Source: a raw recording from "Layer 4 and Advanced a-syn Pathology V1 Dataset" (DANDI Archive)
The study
Alpha-synuclein preformed fibrils, which seed Lewy-like aggregates, were injected into mouse primary visual cortex (V1), and neuronal calcium was imaged there in vivo, in layer 4 at 3-6 months and in Thy1-jRGECO1a mice at about 11-13 months.

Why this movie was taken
It is one of many runs collected to follow V1 activity; this one is a spontaneous activity run in live Thy1-jRGECO1a mouse 1127, 12 months after injection. The file does not say whether it received fibrils or was a control. Two-photon imaging of jRGECO1a, a red calcium indicator in excitatory neurons that brightens when they fire; it does not label aggregates. Left: fluorescence, fixed contrast. Right: same field, dF/F above each pixel's 30th percentile in this clip, black 0% to white +31%; fine speckle is noise and embossed edges are tissue motion. Excerpt of raw frames 1657-2256 of 3000 (10 Hz), 4 averaged per frame: 150 frames, 0.4 s apart, 0-59.6 s. Frames were rigidly aligned (largest shift 3 px), downsized and smoothed in space and time, so brief or weak events may be blurred; bleaching was not corrected. Scale not recorded; orientation may be rotated or mirrored.

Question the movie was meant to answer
What spontaneous calcium activity, if any, occurs in this field, and where, when and how synchronously?

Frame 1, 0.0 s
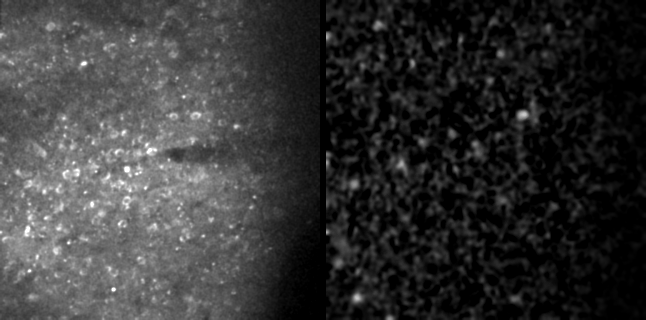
Excitatory neurons of mouse V1 fill this field, carrying jRGECO1a in their cytoplasm. Many somata appear as rings because the indicator is largely kept out of the nucleus, and the haze between them is neuropil, the mesh of dendrites and axons. The dark elongated gap is probably a blood vessel, which holds no indicator. Some compact bright points could be jRGECO1a trapped in lysosomes, as reported in Thy1-jRGECO1a mice (PMC6181368), neurites cut in cross-section, filled cells or, in an animal this old, autofluorescent lipofuscin.

When a neuron spikes, voltage-gated channels admit calcium, which binds the indicator and brightens it within tens of milliseconds; the signal then fades over some hundreds of milliseconds as calcium is cleared. Without a stimulus, such firing reflects recurrent cortical drive, thalamic input and arousal. The run asks how often these cells fire and whether they do so together, since synuclein pathology could alter excitability or synaptic coupling. This mouse's treatment is unknown, and aggregates are not labelled.

At the start the network is in a sparse state. One ring-shaped soma beyond the vessel is clearly above its own baseline, with a few weaker soma-sized rises scattered far apart, while most cells, including some of the brightest, stay near baseline. Resting brightness therefore does not mark firing, and no population-wide event is under way.

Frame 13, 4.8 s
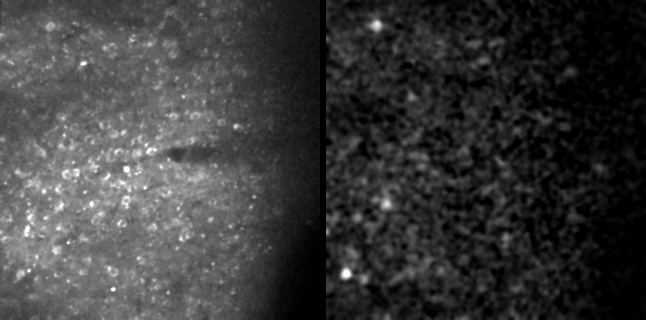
Activity passes from one small set of neurons to another. The ring-shaped soma near the vessel stays above baseline through about 3.2 s, with its strongest signal near 2.4 s, then fades by 4.0 s and is back in the background at 4.8 s. A single spike's calcium should clear sooner, so this cell probably fired repeatedly or in bursts, with pumps and exchangers removing the calcium once firing stopped. Another soma, far from it, is active only around 1.6-2.4 s.

By 4.8 s three widely separated somata are bright, including one toward the top that was already weakly raised at the start. Their neighbours mostly stay quiet, so the cells share timing without forming a local cluster. The neuropil around them also lifts by about 4%, probably a rise in shared synaptic input to dendrites and axons. A focus shift or brighter illumination is less likely, because the fine raw structure of the cells keeps its contrast. Each 0.4 s step is averaged with its neighbours, so rises seen only at 4.8 s may really belong to the step after it.

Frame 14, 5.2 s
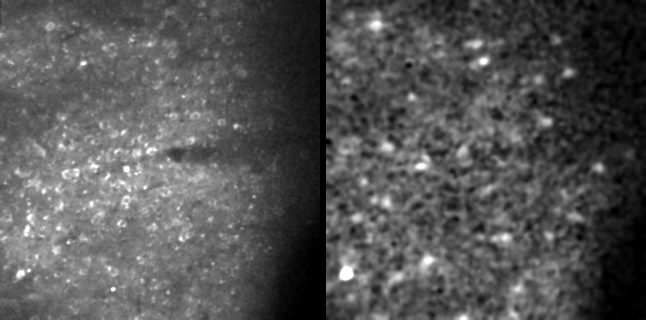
The network moves from sparse firing to a broad, near-synchronous event. Within one 0.4 s step, roughly twenty soma-sized sites brighten across the field, separated by many quieter cells. The cell that was already strongest brightens further, but temporal averaging could have spread its signal back into the step before, so it need not have led. The other two cells raised at 4.8 s stand out no more from their surroundings now, so they did start earlier. No wavefront is visible, but a fast one would be missed at this sampling.

The neuropil rises at the same time almost everywhere, by about 11%, as expected if many axons and dendrites take up calcium during a shared barrage. Recurrent excitation or an arousal-linked input is the probable source; the movie cannot say which. At least one very bright compact point lifts less than its surroundings, which fits a calcium-insensitive object such as lipofuscin or lysosomal indicator. The fine raw structure of quiet cells also stays within about 1% of its earlier contrast. Brighter illumination would have raised it and defocus would have flattened it, so the diffuse rise is most likely neuropil calcium.

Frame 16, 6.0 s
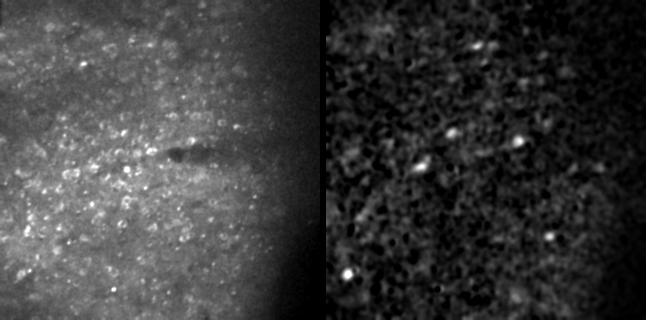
The shared event ends within about 0.8 s, while its membership changes on the way. At 5.6 s many of the first responders are already fading, but three separated somata become much brighter: one at the vessel's edge, one a little way from it and one far across the field. These cells either received their drive later or fired most of their spikes after the main barrage, so the event is loosely synchronous, with no sweep in any one direction.

By 6.0 s only a handful of somata stand out: these late joiners, a persistent pair near the top and two early responders. The cell that was strongest is dimming, probably as pumps and exchangers clear its calcium.

The neuropil falls only modestly at first, then drops almost everywhere in one 0.4 s step, from about 10% to 4% above baseline. Loss of shared input is the likely cause. The vessel's outline changes and the fine raw structure loses about 4% of its contrast in the same step, so tissue or focus movement begins here and makes weak single-cell changes less certain. The diffuse rise came before that movement and is not explained by it.

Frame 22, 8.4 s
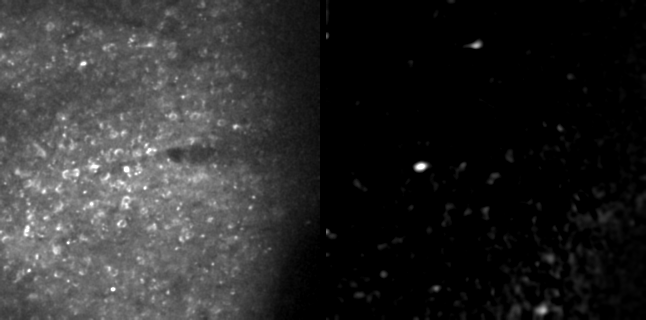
The network falls back to sparse firing, then a few separated neurons become active again. By 6.4 s the late joiners near the vessel have faded, while the one far across the field is nearly gone by 6.8 s; calcium removal has apparently overtaken entry. One of the upper pair instead strengthens, peaks near 6.8 s and stays bright through 8.0 s, probably from repeated spiking that outlasts the shared event.

At 7.6 s an early responder well away from the vessel's end, which had dropped to about half its peak by 7.2 s, brightens strongly again together with a distant soma near the field's edge and several weaker sites. This smaller coactivation suggests that some neurons are recruited repeatedly, though two episodes cannot establish a stable ensemble.

Tissue or focus movement is strongest here: the fine raw structure is weakest between 6.4 and 7.2 s and has recovered by 8.0 s. The weaker sites and the streak along the vessel's edge at 7.2-7.6 s are therefore ambiguous. By 8.4 s the returning cell stays bright as the other two dim, and diffuse signal drops across most of the field but less in one corner. Since sharpness is already restored, this drop more likely reflects less neuropil calcium than lost focus.

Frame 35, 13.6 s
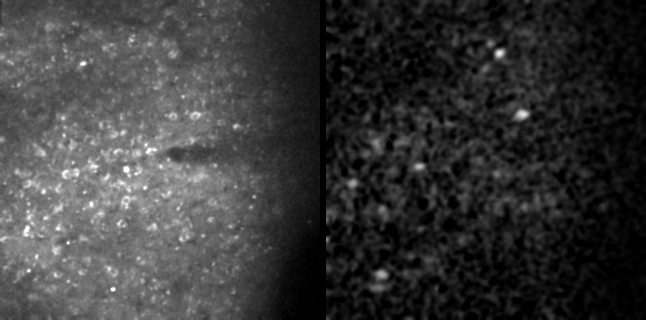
Sparse firing resumes after a brief trough. At 9.2 s nearly every soma and the neuropil sit at or below baseline, the neuropil by about 5%. The fine raw structure keeps almost all its contrast, within about 2%, so the dip is probably a real low in neuropil calcium, as withdrawn shared input would give, with little help from focus or brightness. The soma that was brightest at 8.4 s is visible again at 10.0 s, then stays weakly raised.

By 11.2 s three other, widely separated neurons are active, and their timing then diverges. One toward the top stays bright and is strongest near 12.8 s, which suggests sustained or repeated spiking. A ring-shaped soma near the vessel weakens, then recovers by 13.6 s, probably through renewed firing. The third, strongest near 10.8 s, fades by 12.0 s and returns only weakly. These cells therefore coincide without staying locked together.

At 13.6 s another distant soma joins and the neuropil lifts broadly, by a few percent. Shared input may be building.

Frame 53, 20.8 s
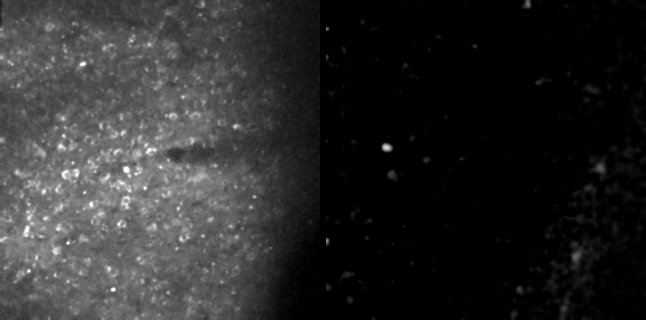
Firing stays sparse at first, then a small set of neurons fires together near 20.0 s. The ring-shaped soma near the vessel reaches its strongest response here at 14.8 s, bright enough to show in raw fluorescence, and is near background by 16.0 s. It probably fired a burst whose calcium was then cleared. Two adjacent somata far from it peak at about 15 s too. The soma toward the top dims, returns from 15.2 s and is lost by 18.4 s, which suggests repeated bouts.

Between 19.6 and 20.4 s about seven widely separated somata rise together while the neuropil lifts by about 5%, a smaller version of the event at 5.2 s. At least four took part then too: that event's strongest cell, the top soma raised at 4.8 s, one of the upper pair and a cell on the dim side. This fits a subset of neurons that shared drive recruits preferentially.

By 20.8 s one member, strongest at 20.4 s, stands out with a weaker neighbour, while neuropil falls across nearly the whole field except its dimmest side. Fine raw structure weakens by only 2-3%, so movement explains little of this fall, and waning input is more likely.

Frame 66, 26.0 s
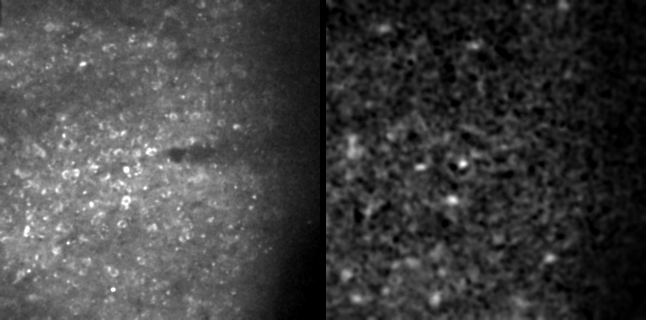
Small, changing sets of neurons keep firing, and by 26.0 s more cells are active together. The soma that stood out at 20.8 s is silent by 21.6 s, but one on the dim side peaks then, so the field-wide trough was not network silence. At 22.4 s several widely separated somata rise together, and most fade by 23.2 s. One of them, far from the vessel, stays raised, is strong at 24.4-25.2 s and is weaker by 26.0 s, probably because it kept spiking faster than its calcium could be cleared.

At 26.0 s roughly ten scattered soma-sized sites are raised. One was already active at 24.4-25.2 s, and another returns more strongly after a lapse. The neuropil also lifts by about 6%, and fine raw structure holds its contrast, so shared input is the likely cause. A compact bright point next to one active cell shows up dark because it gains little as its surroundings brighten. It is a different point from the one cited at 5.2 s, and its steadiness likewise fits calcium-insensitive material such as lipofuscin or lysosomal indicator.

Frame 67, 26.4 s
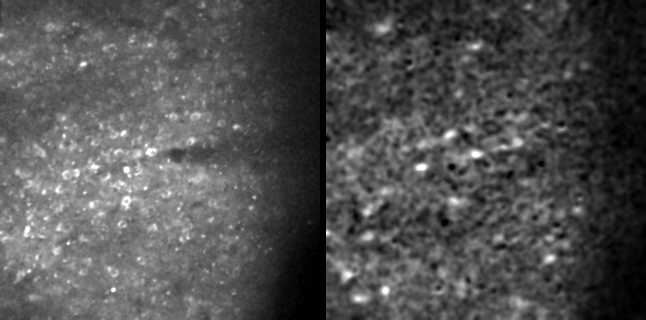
The network steps up from scattered firing into a second broad coactivation, with fewer cells bright at once than in the burst at 5.2 s. Within 0.4 s a ring-shaped soma at the vessel's end goes from near baseline to among the strongest signals. A compact cell some way from it, already raised at 26.0 s, strengthens further; it is the neuron that fired strongly at 5.2-8.8 s. The strongest cell of the 5.2 s burst and one of its upper pair are rising again as well, so some neurons are recruited by more than one event. New spikes probably admit calcium faster than it is cleared. Meanwhile one soma between the vessel-end cells weakens and another far away is nearly lost, so recruitment and dropout overlap.

The neuropil lifts to about 11% across most of the field, as a shared synaptic barrage would produce. Small tissue displacement still contributes along the vessel's edge, where a streak appears, so the vessel-end soma is less certain than the distant cells. A bright spot beside the dark-cored point vanishes at the same time; it had been raised since 23.6 s in a still image, so it was probably a neuron that stopped firing.

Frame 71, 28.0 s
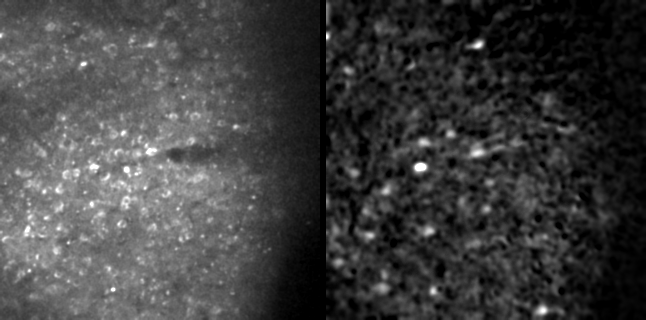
The second coactivation breaks up over about 1.6 s, with each cell following its own time course rather than switching off together. The compact cell near the vessel stays bright throughout and is strongest at 28.0 s, visible in raw fluorescence too, so it probably keeps spiking and admitting calcium faster than it clears. A neighbour flares at 26.8 s and, more weakly, again at 28.0 s, as two brief bursts would. The ring-shaped soma at the vessel's end holds until 27.6 s and then dims, though the streak attached to it means movement may add to its signal. A soma far across the field strengthens to about 27.2 s and persists, while others fade.

New somata appear at 27.6 s, and one near the field's far edge is stronger by 28.0 s, so recruitment continues as the shared event wanes. That late recruit also fired with the compact cell near 8.0 s, so the pairing recurs.

The neuropil stays about 10% up to 27.2 s, then falls, first toward one corner. Fine raw structure changes by only about 1% meanwhile, so waning shared input is a better explanation than focus drift.

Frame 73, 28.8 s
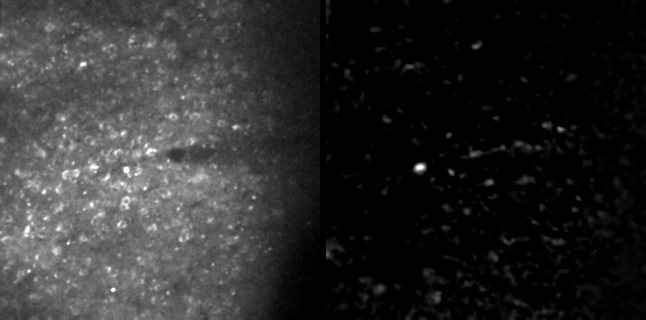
The second coactivation ends, leaving one clear survivor. The compact cell near the vessel stays strongly raised, while the other somata active at 28.0 s weaken by 28.4 s and are faint or lost by 28.8 s. Those cells have probably stopped spiking, so calcium removal now exceeds entry. The late recruit near the far edge fades just as fast, as expected after a short burst. The survivor is itself dimmer in raw fluorescence at 28.8 s, so its firing may be slowing or already over.

The neuropil falls in two steps, unevenly at first and then almost everywhere, to about 2% below baseline. Waning shared input is the likely reason: fine raw structure keeps its contrast within about 1%, whereas a brightness change, or light absorbed by extra blood after activity, would have dimmed it in proportion, and defocus would have flattened it. The streak along the vessel outlasts the ring-shaped soma's signal, which favours tissue displacement over firing there.

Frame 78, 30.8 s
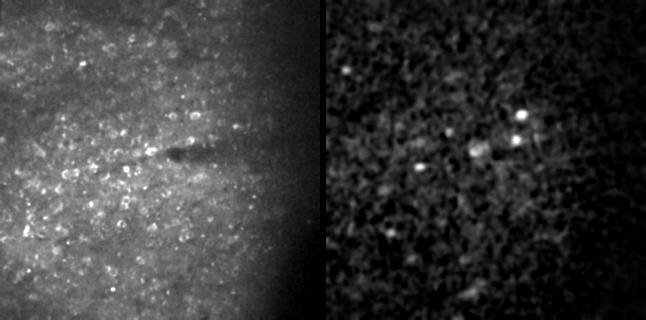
Firing passes to a new small set of neurons after a brief trough. The compact survivor is almost lost at 29.2 s, when nearly every soma and the neuropil are at or below baseline. Its calcium was probably being cleared, and with fine raw structure nearly unchanged the neuropil low, about 4% below baseline, more likely reflects little shared input than lost focus.

At 29.6 s three other somata emerge: a ring-shaped cell near the vessel, one at the vessel's edge and one well beyond the opposite end, the neighbour that flared during the second coactivation. All strengthen by 30.0 s, then diverge. The first two stay bright through 30.8 s, the ring-shaped one visibly so in raw fluorescence, which suggests sustained spiking. The third fades, as a shorter burst would.

The compact cell returns at 30.4 s and brightens by 30.8 s, so it probably fired again. A soma at the vessel's end rises too, though the altered vessel outline makes movement a rival explanation there. The neuropil recovers unevenly, first on the ring-shaped soma's side of the vessel, so renewed input may reach the two sides at different times.

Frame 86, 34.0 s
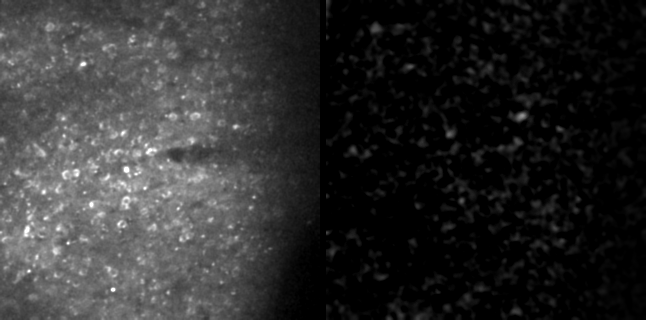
A brief coactivation of several scattered neurons gives way to one persistently active cell. At 31.2 s the ring-shaped soma and its partner at the vessel's edge stay strong, while two distant somata brighten sharply, so recruitment is still under way. By 32.0 s those two are faint or lost, as is the compact cell, and the vessel-edge soma fades over the next 0.8 s. Their spiking has probably slowed or stopped, letting calcium clearance win. The soma at the vessel's end shrinks to a thin streak along the vessel, so movement remains a rival explanation there.

The ring-shaped soma stays raised through 33.6 s, about 4 s in all, far longer than one spike's calcium should last, so it probably fired repeatedly. Another soma joins at 32.8 s and is still bright at 33.6 s, without a broad surge.

At 34.0 s nearly all cells and the neuropil drop together in one step, with the ring-shaped soma faintly visible. The neuropil only returns to its baseline, and fine raw structure is unchanged, so shared input has probably eased; this does not show that all firing stopped.

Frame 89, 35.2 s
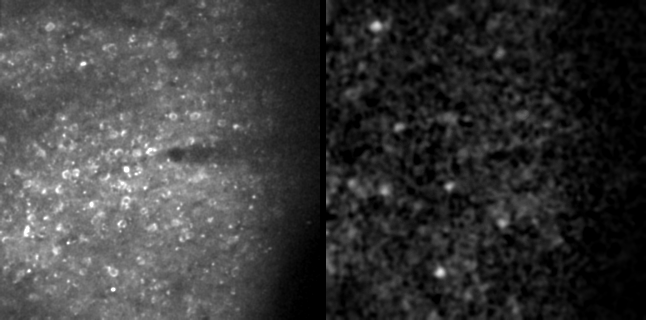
Sparse firing continues through the trough, then more neurons join as the neuropil recovers. At 34.4 s one soma, faintly raised at 34.0 s, brightens sharply while the diffuse signal stays near its floor, so the trough again was not network silence. The ring-shaped soma near the vessel is lost in the same step, ending its long bout.

By 34.8 s a second soma, weak one step earlier, is strongest, and one far toward the top climbs through 35.2 s, probably with repeated spiking. The 34.4 s leader is gone by 35.2 s, its calcium apparently cleared. Meanwhile a distant soma jumps from near baseline within 0.4 s, as a burst would, and several weaker sites rise. These staggered onsets fit a loose hand-off, without the abrupt recruitment seen at 5.2 s.

The neuropil lifts in two steps to about 4% on both sides of the vessel. Renewed shared input is the likely cause, since such a lift goes well beyond the small change in fine raw structure.

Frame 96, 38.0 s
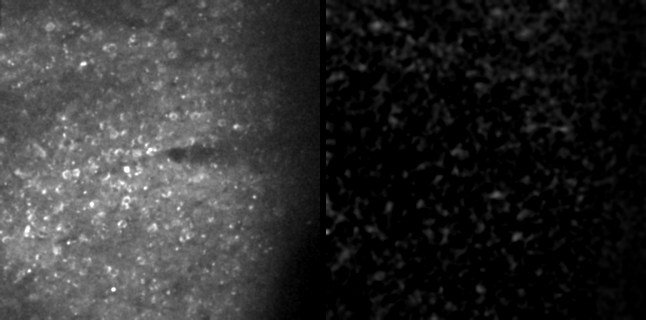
Activity turns over from one scattered set of neurons to another, then falls into a shallow trough. A ring-shaped soma well below the vessel peaks at 35.6 s, bright in raw fluorescence, while most other cells active at 35.2 s fade. It and the soma toward the top weaken by 36.0 s, probably because spiking slowed and calcium clearance won.

By 36.8 s three widely separated somata, none prominent at 36.0 s, are strong, with several weaker sites. This is a smaller coactivation than those near 5.2 and 26.4 s, with a neuropil lift of about 5%, half as large. The group dims together by 37.2 s, as short bursts would, though one signal broadens as it fades; a neighbouring cell could explain that.

From 37.2 to 38.0 s the neuropil and nearly all somata fall in two steps, least toward the top. The neuropil only returns to baseline, well short of the lows at 8.8, 20.8 and 29.2 s, and fine raw structure stays the same, so easing of shared input is the simplest reading. Few cells fire at this moment.

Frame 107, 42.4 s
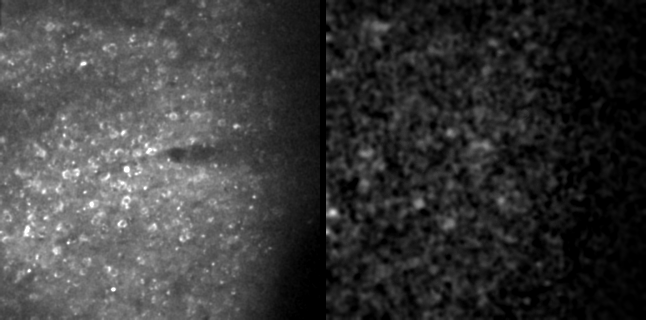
Firing continues in small, changing sets, with two brief single-cell bursts on either side of a trough deeper than the one at 38.0 s. At 38.8 s several scattered somata rise weakly, more of them around the vessel than elsewhere. Most are faint or lost by 39.6 s, as short bursts would be. A compact soma at the vessel's end, weak at 39.6 s, flares at 40.0 s with little company. Its rounded signal, without a streak, favours spiking over tissue displacement there.

By 40.8 s that cell is lost and almost all neuropil is about 2% below baseline. Fine raw structure keeps its contrast, so this is probably low shared input, with no sign of a focus or brightness change. Yet another compact soma, some way from the vessel's end and faint at 40.8 s, is strongly bright by 41.6 s while its surroundings stay low, so individual neurons can fire without detectable shared drive.

By 42.4 s its calcium has mostly cleared. Several separated somata, the strongest at the field's near edge, are raised as the neuropil lifts by about 4%, probably from renewed input.

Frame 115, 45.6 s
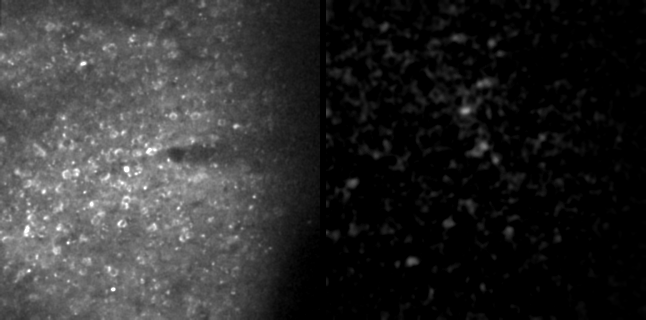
Firing passes from scattered weak responders to a loose group of neurons far below the vessel. The soma at the field's near edge fades by 42.8 s as another, some way from it, peaks. Between 42.8 and 43.6 s two somata near the bottom become the strongest signals. The brighter, the ring-shaped soma that fired at 35.6 s, also stands out in raw fluorescence, and a weaker third lies beyond them. They sit several soma widths apart, so they may share local input, though chance could also align them. The brighter cell is much weaker by 44.4 s, as expected once a burst ends and its calcium is cleared; its partner fades more gradually. By 45.2 s a different soma between them is raised and persists to 45.6 s.

The neuropil is about 6% up at 42.8-43.2 s, more than during the small coactivation at 36.8 s although few somata are bright, so diffuse input and somatic firing are only loosely linked. It is back near baseline across the field by 44.4 s. Fine raw structure changes little, so waning shared input is the likely reason. By 45.6 s a soma above the vessel brightens, so firing continues in the trough; the irregular signal at the vessel's end could be movement.

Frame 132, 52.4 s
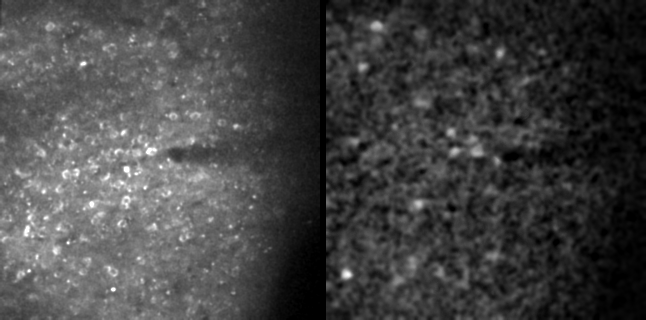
Firing keeps moving between small sets of neurons, and by 52.4 s about ten scattered cells are active together. The soma above the vessel is lost by 46.8 s, when three somata below the vessel and one near its end are raised. By 48.0 s a different cell just beyond the lower group dominates; by 48.8 s it is nearly gone and its neighbour, faint before, is the strongest. Local excitation could produce this hand-off, but independent bursts could too.

The ring-shaped soma near the vessel, active in long bouts earlier, is raised again at 48.0 s, peaks around 49.6-50.0 s and is still visible at 51.2 s as neuropil falls, which suggests repeated spiking without strong shared drive. The soma toward the top that fired at 11-18 s is active at 48.0 s and again from 50.4 s.

At 52.4 s the neuropil lifts nearly everywhere, by about 7%, as during earlier coactivations. Fine raw structure is unchanged, so shared input is the likely cause. The distant compact signals are firmer evidence of firing than those crowded at the vessel's end.

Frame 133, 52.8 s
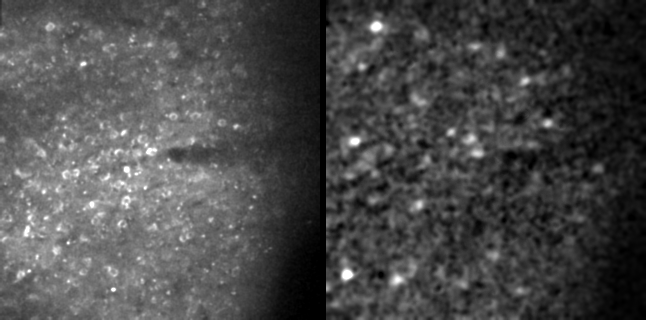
The scattered firing at 52.4 s grows into a third broad coactivation, with new neurons recruited across the field within 0.4 s. A soma at the field's edge goes from weak to among the strongest signals. Another in the lower field, barely raised before, becomes bright, as does one beyond the vessel. The top and bottom-corner somata, already active, brighten further, probably because continued spiking admits calcium faster than it is cleared. Both also fired in the events at 5.2 and 20.0 s, and the corner cell at 26.4 s too, as does a dim-side cell rising now, so part of this membership is recurrent. The cells are far apart and show no sweep, so widely distributed drive is more likely than local spread, though a fast wave could be missed.

Dropout overlaps recruitment again: near the vessel's end one soma-sized signal is lost while a neighbour strengthens, and some distant cells dim. The neuropil rises a little more, from about 7% to 8-9% throughout the measurable field, as a continuing barrage would give. Tissue movement may still contribute along the vessel, where a faint streak appears.

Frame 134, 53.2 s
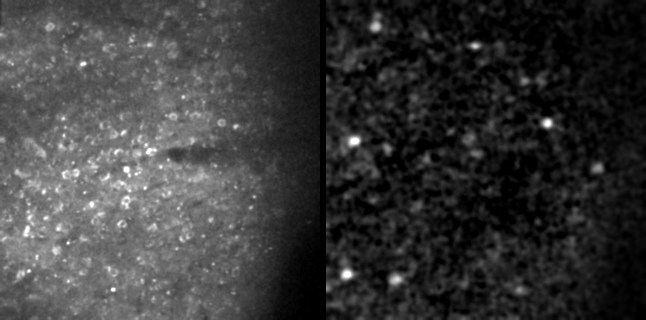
The third coactivation narrows within 0.4 s to a few widely separated neurons. The somata at the field's edge and in the lower field stay strong, so they probably kept spiking or had taken up enough calcium that clearance has not caught up. A second ring-shaped soma above the vessel, farther toward the dim side than the one followed before and moderate at 52.8 s, is now among the strongest, and a cell farther out on the dim side also strengthens slightly. Because both gain while the surrounding signal falls or stays flat, renewed spiking is more likely than an optical change.

The group at the vessel's end fades together, several scattered recruits are nearly lost, and the top soma dims. Their bursts have probably ended. The neuropil collapses almost everywhere in the same step, from about 8% to 3% above baseline, least on the dim side. Waning shared input fits, as at the end of the earlier events; fine raw structure holds its contrast, which argues against a focus or brightness change.

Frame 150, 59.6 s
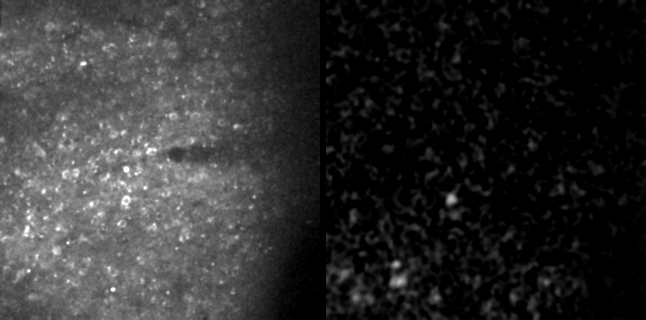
The third coactivation gives way to one outlasting neuron and then to sparse, shifting firing that lasts to the end of the clip. At 53.6-54.0 s the second ring-shaped soma is by far the strongest signal, peaking about 40% above baseline while nearly every other cell and the neuropil are at or below theirs. It probably kept spiking after the shared drive had gone. By 54.4 s it too is fading, and the others strong at 53.2 s are faint or lost.

At 55.2 s four separated somata are clearly raised. The strongest was weak from 53.2 s and stays faintly visible to 57.6 s, which suggests a burst within longer, low-rate firing. Single bright cells dominate at 56.4 and 58.4 s. At 59.6 s a ring-shaped soma from the 55.2 s group returns, as does a lower-field cell from the coactivation, beside a smaller active spot.

The neuropil lifts unevenly at 56.4 and 58.4 s and falls between and after, with fine raw structure steady, so uneven input is likely. Overall, three broad, loosely synchronous events interrupted mostly asynchronous firing. Some neurons joined several events while others changed company, which suggests a recurring subset within a shifting population. None of this can be attributed to synuclein pathology here.

